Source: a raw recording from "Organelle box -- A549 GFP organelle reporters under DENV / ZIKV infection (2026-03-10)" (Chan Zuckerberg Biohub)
The recording: live A549 human lung adenocarcinoma cells from the dengue-infected well C4, one field in two grey panels. Left: GFP-tagged SLC3A2, a plasma membrane marker, as a maximum projection that may not span the full cell depth. Right: label-free phase, one plane, reconstructed from brightfield. Spinning-disk confocal, 0.353 µm per pixel. Only 4 frames, at 0, 6, 12 and 18 h after the first frame; filming began a few hours after virus was added, exact delay and dose not given. No channel reports which cells are infected. Cells can move, divide or detach unseen between frames. Fluorescence is reduced in size, with gamma 0.7 and fixed contrast, so the brightest parts can saturate; bleaching, drift and focus are not corrected.

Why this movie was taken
It is one of many fields in a collection following different GFP organelle markers in dengue-infected, Zika-infected and uninfected wells. With this marker there are 16 dengue, 16 Zika and 31 uninfected fields. Fields of one well may overlap and are not independent replicates. This field was not chosen for what it shows and may be uneventful.

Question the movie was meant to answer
Do the SLC3A2 signal, cell shape or cell number change over 18 h in the dengue-infected well, and does any change differ from that in uninfected wells?

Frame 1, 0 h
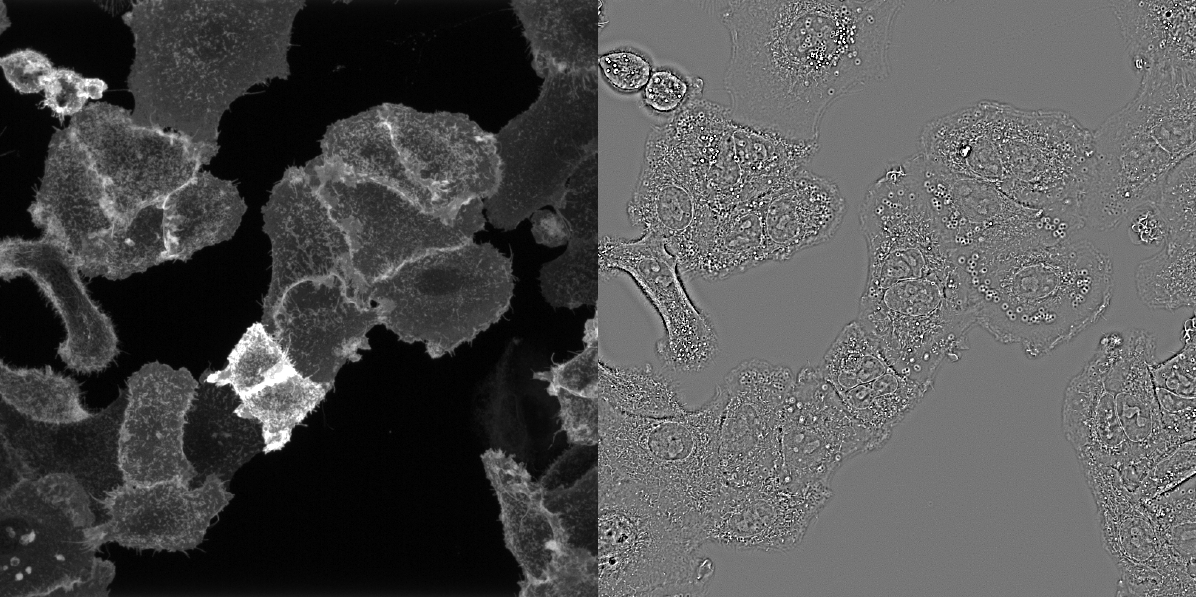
These A549 cells carry GFP on SLC3A2 (CD98 heavy chain), a single-pass glycoprotein that normally escorts amino acid transporters such as LAT1 to the plasma membrane and supports integrin signalling [PMC10562705]. Dengue is known to enter by endocytosis and replicate on remodelled ER, so any change at the surface would probably be indirect, through altered protein synthesis and trafficking, cell stress or loss of adhesion.

At this point the cells are mostly well attached, spread in islands with about a third of the substrate open. SLC3A2 outlines most cells and marks short surface ridges and dots, probably microvilli and membrane folds, plus fine spikes at free edges. It is brighter along contacts, where two membranes meet or overlap and the projection adds their signal. Reporter level varies widely: two small adjoining cells, possibly sisters, far outshine the broad, flat cells, through higher expression, more membrane per area, or both. At the other extreme, cells of the right-hand island have only a faint internal haze around their nuclei and no marked surface. One flat cell holds bright internal bodies about 1.5 to 3 µm across, some ring-shaped, probably macropinosomes or other large vacuoles lined with surface membrane.

Phase shows intact nuclei and many granules or vesicles, perhaps lipid droplets. At least two flat cells, in the upper left island and at the upper right, already have two nuclei. Two rounded, refractile cells joined side by side next to one island could be dividing, newly divided or dying. None of this identifies infection; it is the baseline, hours after virus addition.

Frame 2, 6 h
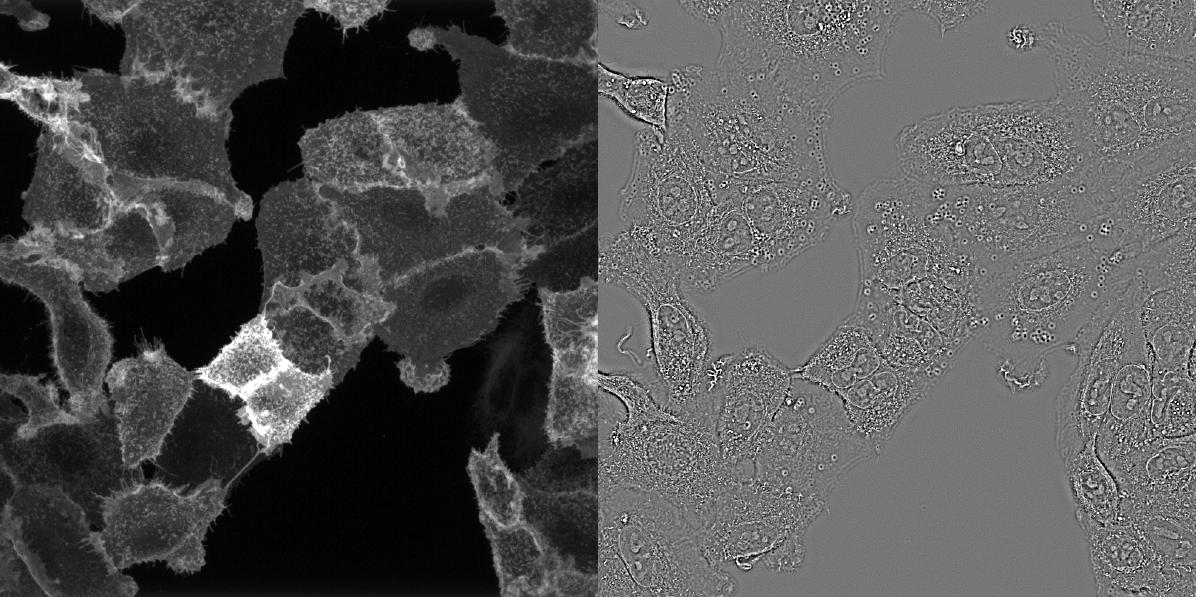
The A549 cells kept crawling, spreading and rearranging their contacts, and covered substrate rose from about 64% to 74% of the field with no widespread rounding or detachment. In the upper island, the top cell flattened and reached the large neighbouring cell. SLC3A2 over its body dropped by about a quarter and became sparser, as expected if ridges and microvilli unfold into a broader surface, though bleaching or lower reporter level could contribute. Contacts that were narrow lines are now wide bands, probably lamellae sliding over neighbours and doubling the membrane in projection.

One cell probably divided. Next to the high-expressing pair, a cell with a single oval nucleus at 0 h is now two smaller cells, each with a nucleus and with a new SLC3A2-lined contact between them; migration of a neighbour could mimic this.

The two rounded cells are gone, and a bright, re-attached cell with fibrous processes lies there against the island, its tail running out of the field. At least one probably re-adhered, favouring division over death, but the six-hour gap hides its path and the other's fate.

The high-expressing pair stays bright and attached, suggesting a stable expression difference. The bright internal bodies of the lower flat cell are no longer evident, so that compartment may have dispersed or the cell may have moved. All this fits ordinary motility and growth and does not show a dengue effect.

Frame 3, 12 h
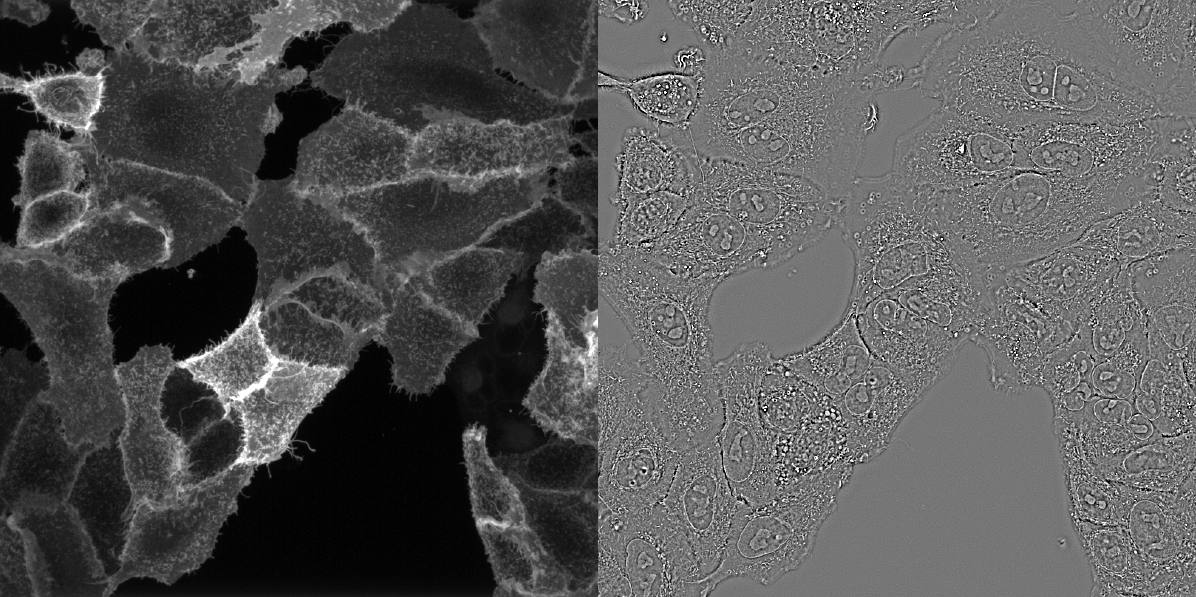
The A549 cells are still proliferating and closing the open substrate, with covered area now about 82%, so this well shows no net loss of cells at 12 h. In three places one cell at 6 h is now two smaller adjoining cells: at the left edge, beside the high-expressing pair, and at the gap margin where a cell with a rounded protrusion stood. A dim cell near the lower left may be a fourth. Division between frames is the likeliest explanation, though migration could mimic it. The two cells beside the bright pair are both SLC3A2-dim, like their presumed mother, consistent with inherited reporter level. Both are unusually granular in phase, perhaps from vesicles or lipid droplets; infection cannot be inferred.

The cells of the right-hand island that lack surface SLC3A2 changed their nuclei. Two large oval nuclei stood there at 6 h; now there are about six or seven rounded or lobed nuclear bodies of unequal size, several ringed by faint internal signal. Faulty mitosis that left multiple nuclei would explain this, but without marked cell borders the bodies may belong to several cells, and some may have moved in.

Neighbouring islands now touch, enclosing a cell-free hole. The wide overlap below the large upper-left cell has narrowed to a thin contact, so lamellar overlap is reversible. The bright fibrous cell has withdrawn its fibrous sheet into a compact body fringed with spikes, probably retraction fibres and filopodia. The high-expressing pair covers roughly half as much area again as at 0 h and is about a fifth dimmer per area without losing total signal, as spreading predicts.

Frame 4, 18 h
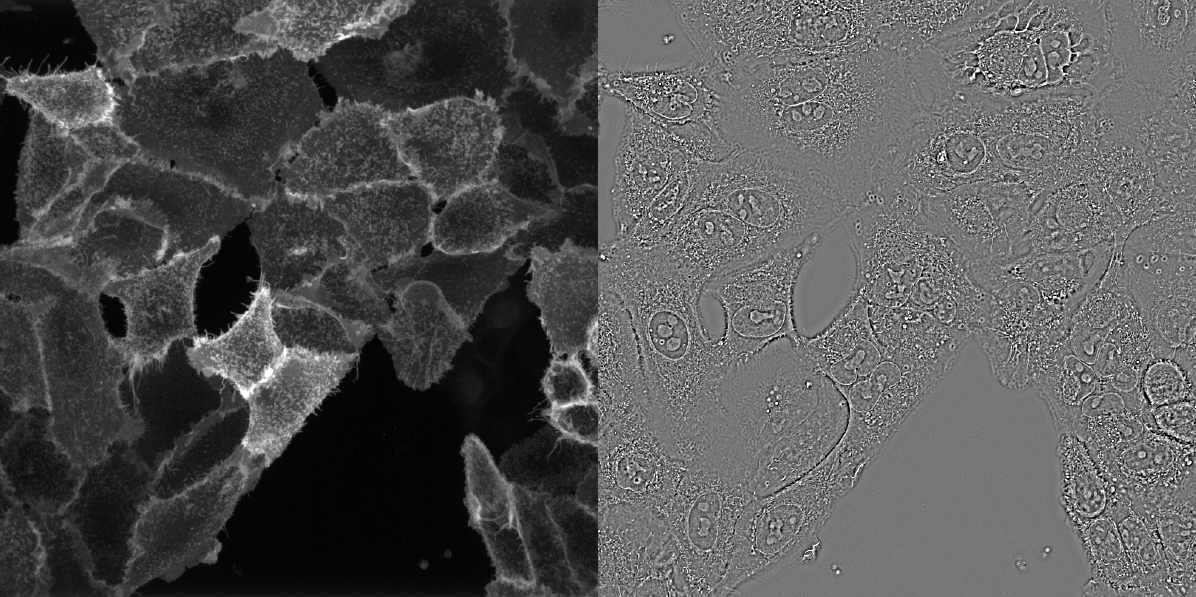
The A549 cells kept crawling and spreading but closed substrate more slowly, covered area rising only from about 82% to 84%. One cell, probably the narrow one below the enclosed hole, moved up into it and split it into two smaller gaps. Spikes at its rear, likely retraction fibres, point back to where it was and suggest pulling against adhesions. Dim membrane now spreads across the vacated space, beside a dim spindle-shaped cell that is probably one of the granular pair. Phase shows few granules there, but no clear nucleus either, so the cell bodies may lie outside the phase plane and the loss of granularity is uncertain.

The compact left-edge pair flattened and lost its strong outlines, supporting the division reading. At the right margin, where attached bright cells lay at 12 h, two small, rounded, SLC3A2-rimmed cells now adjoin each other and may be new daughters, though stress rounding is possible. The cluster of unequal nuclei in the reporter-poor cells beside them persists, so it is not a passing stage of one mitosis.

The upper-right flat cell, which had two nuclei in every earlier frame, now has a refractile, scalloped border around both nuclei in phase, perhaps from contraction, vacuoles or injury, while dim SLC3A2 membrane still spreads around it.

SLC3A2 remains at the surface of expressing cells, and the bright pair persists. The 18 h show no general rounding or cell loss, but infection is unmarked and only uninfected fields could reveal a subtler dengue effect.

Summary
SLC3A2 (CD98 heavy chain) normally carries amino acid transporters to the plasma membrane and supports integrin signalling, so here it traces the surface, ridges and contacts of most A549 cells. Most cells began at 0 h in attached islands with open substrate between them. By 6 h they had flattened and reached neighbours, overlapping in wide bands that later narrowed. One cell beside the brightest pair had probably divided, and at least one of two rounded cells had probably re-adhered.

By 12 h new pairs of small adjoining cells suggested divisions in at least three more places, joined islands enclosed a cell-free hole, and cells lacking surface reporter showed a cluster of unequal nuclei. By 18 h a cell had probably crawled into the hole and split it, trailing likely retraction fibres, and two rounded cells at the right margin may have been new daughters. Crawling, spreading and probable division raised the covered area from about 64% to 84%, mostly by 12 h, though the large lower gap stayed open. SLC3A2 remained at the surface of expressing cells throughout. The brightest pair stayed attached while its signal dimmed as it spread.

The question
This movie answers partly. Cell shape changes clearly at 6, 12 and 18 h through spreading, local rounding and contact rearrangement. Cell number probably rises, from one likely division by 6 h and at least three more by 12 h, but cells cross the field edges and no full count was made. SLC3A2 stays at the surface in all four frames. From 0 to 18 h the bright pair loses about a quarter to a third of its brightness per area, while its total signal stays within about 20%, so spreading explains much of the dimming; saturation limits this.

One movie cannot show a difference from uninfected wells, but other fields of the collection give context. Covered area rose from 62% to 83% in a second dengue field and from 38–49% to 62–73% in four uninfected fields, so spreading and growth are not peculiar to infection. Median SLC3A2 signal over covered area fell by about 13–17% here, changed by 5% or less in the second dengue field, and was unchanged to nearly 30% higher in the uninfected ones. If exposures matched, general bleaching alone is an unlikely cause, but the dengue fields began denser, fields of one well are not independent, and infection is unmarked. No dengue effect is shown; the frames argue only against widespread cell loss or loss of surface SLC3A2 here.

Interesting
1. Some cells in the right-hand island have almost no surface reporter from 0 to 18 h, only a faint internal haze and rings around nuclei, perhaps weak reporter held in ER and nuclear envelope, or autofluorescence. Between 6 and 12 h their two large nuclei gave way to about six or seven unequal bodies, still clustered at 18 h. Failed mitosis is one known source of multinucleate cells [PMC4562906]; several overlapping cells could look alike. Fairly sure of the nuclear change, not its cause. Test: CD98 antibody, and frequent imaging with nuclear and membrane dyes.

2. Large round granules, abundant in the central cells at 0 h and still common at 6 h, are mostly gone by 12 h. Lipid droplet use is possible, and dengue is known to trigger lipophagy in other cells [PMC3185800], but similar granules also become fewer by 18 h in a cell of an uninfected field, and focus shifts alter their look. Low confidence in any link to infection. Test: neutral-lipid dye, z-stacks and infection staining.

3. Two flat cells, at the upper left and upper right, already have two nuclei at 0 h, with no SLC3A2 boundary between them. Uninfected fields contain such cells too, so failed cytokinesis or fusion need not involve virus. The upper-right one is probably the cell with the scalloped perinuclear border at 18 h, from contraction, vacuoles or injury. Good confidence in binucleation, low in the later cause. Test: frequent imaging with nuclear and viability markers.

